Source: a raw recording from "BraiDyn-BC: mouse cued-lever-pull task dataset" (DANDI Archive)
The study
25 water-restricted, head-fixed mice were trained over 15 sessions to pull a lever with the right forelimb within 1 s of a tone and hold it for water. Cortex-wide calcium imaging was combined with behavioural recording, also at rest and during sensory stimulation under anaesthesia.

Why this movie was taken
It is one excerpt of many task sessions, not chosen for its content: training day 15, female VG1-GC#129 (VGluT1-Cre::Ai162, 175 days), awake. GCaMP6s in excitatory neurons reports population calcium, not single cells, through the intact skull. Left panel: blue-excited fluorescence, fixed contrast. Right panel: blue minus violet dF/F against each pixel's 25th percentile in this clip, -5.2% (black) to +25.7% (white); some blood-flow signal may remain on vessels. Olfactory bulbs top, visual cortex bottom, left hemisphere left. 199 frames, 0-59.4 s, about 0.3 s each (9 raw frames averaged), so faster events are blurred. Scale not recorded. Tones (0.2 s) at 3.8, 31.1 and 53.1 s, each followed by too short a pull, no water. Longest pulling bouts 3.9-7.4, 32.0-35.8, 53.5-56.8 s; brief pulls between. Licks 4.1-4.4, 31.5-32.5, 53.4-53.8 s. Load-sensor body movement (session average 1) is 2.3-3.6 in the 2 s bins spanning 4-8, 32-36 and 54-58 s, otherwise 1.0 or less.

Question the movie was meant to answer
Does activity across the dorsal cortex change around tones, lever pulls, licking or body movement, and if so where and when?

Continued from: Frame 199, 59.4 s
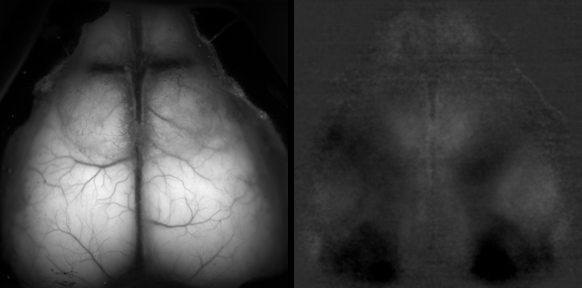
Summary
Excitatory neurons across the dorsal cortex switch between a few regional activity patterns, often matched across hemispheres, probably through callosal links and shared drive. The cortex was never simply on or off. In one pattern, lateral face or whisker and inner limb/trunk somatosensory areas are active, usually with the olfactory bulbs. This pattern follows movement: between trials every clear somatosensory peak came within about 0.7 s after the start of a brief lever pull (12.3, 15.6, 41.4 s), and the bulbs rose after all 12 brief pulls. In another, medial frontal and retrosplenial cortex are active while the sensory areas are low (17.1, 30.9, 46.2 s). Visual cortex varies more independently, sometimes on one side only.

Around each tone (3.8, 31.1, 53.1 s), the cortex moved within about half a second into the bilateral somatosensory pattern; before the first tone, anterolateral frontal cortex was already rising (3.0-3.3 s). The pattern strengthened during pulling and licking to 17-21% on average (4.8, 32.1, 54.3 s), against about 4-10% after most brief pulls, probably through touch and body-position input. Medial frontal activity waned earliest during the first two bouts. Near or after pull end, lateral areas generally faded first and limb/trunk areas outlasted them (8.4, 36.3, 57.3 s), although the left lateral focus lingered after the third. Switching continued to the end, when medial frontal cortex outlasted retrosplenial cortex (59.4 s).

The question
The movie answers this partly. Activity changes around all three task bouts: lateral and limb/trunk somatosensory cortex rises on both sides, with weaker anterolateral frontal activity (3.6-4.8, 31.2-32.7, 53.1-54.3 s), and stays raised through much of the pull (35.4 s) before breaking up near its end. Pulling, or body and face movement that goes with it, is the best supported link, since brief pulls without tone or licks were followed by a weaker form of the same pattern. In an earlier session of this mouse (day 7), eleven tones that drew no pull gave no consistent somatosensory or bulb rise, so the tone alone is an unlikely cause, though the animal may have been less engaged then. Around the three trials themselves, tone, licking, pulling and body movement overlap and 0.3 s averages blur their order, so their shares cannot be separated. Activity beyond the last lick shows that licking alone is insufficient. The limb areas showed no consistent right-forelimb bias.

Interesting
1. The bulbs rise with somatosensory cortex after pulls, usually peaking 0.4-1.0 s after a brief pull starts (9.9, 15.9, 47.1 s), and tend to be low when retrosplenial cortex is high. Sniffing, breathing or arousal tied to the movement could link them. I am confident of the timing, less of its cause; in another trained mouse the bulb response to brief pulls was much weaker. Recording respiration, whiskers and pupil, then blocking nasal airflow, would test this.

2. A compact left lateral focus persists late in every long pull bout (7, 35.4, 57.3 s), outlasting licking and its right counterpart. It also stood out at 42.6 s without licks. It could represent right-sided face or whisker movement, or forelimb input. The recurrence is clear; its identity is uncertain. Somatotopic mapping and face and paw video would help.

3. Visual areas activate unequally and can fall within about 0.3 s (3.6, 58.5 s). The uncorrected fluorescence falls about as much, and blood flow lags activity by close to 1 s [PMC4922613], so abrupt changes in firing are likelier than blood flow, with moderate confidence. Eye tracking, retinotopic mapping, separate violet traces, a calcium-independent GFP control and electrodes could separate them.

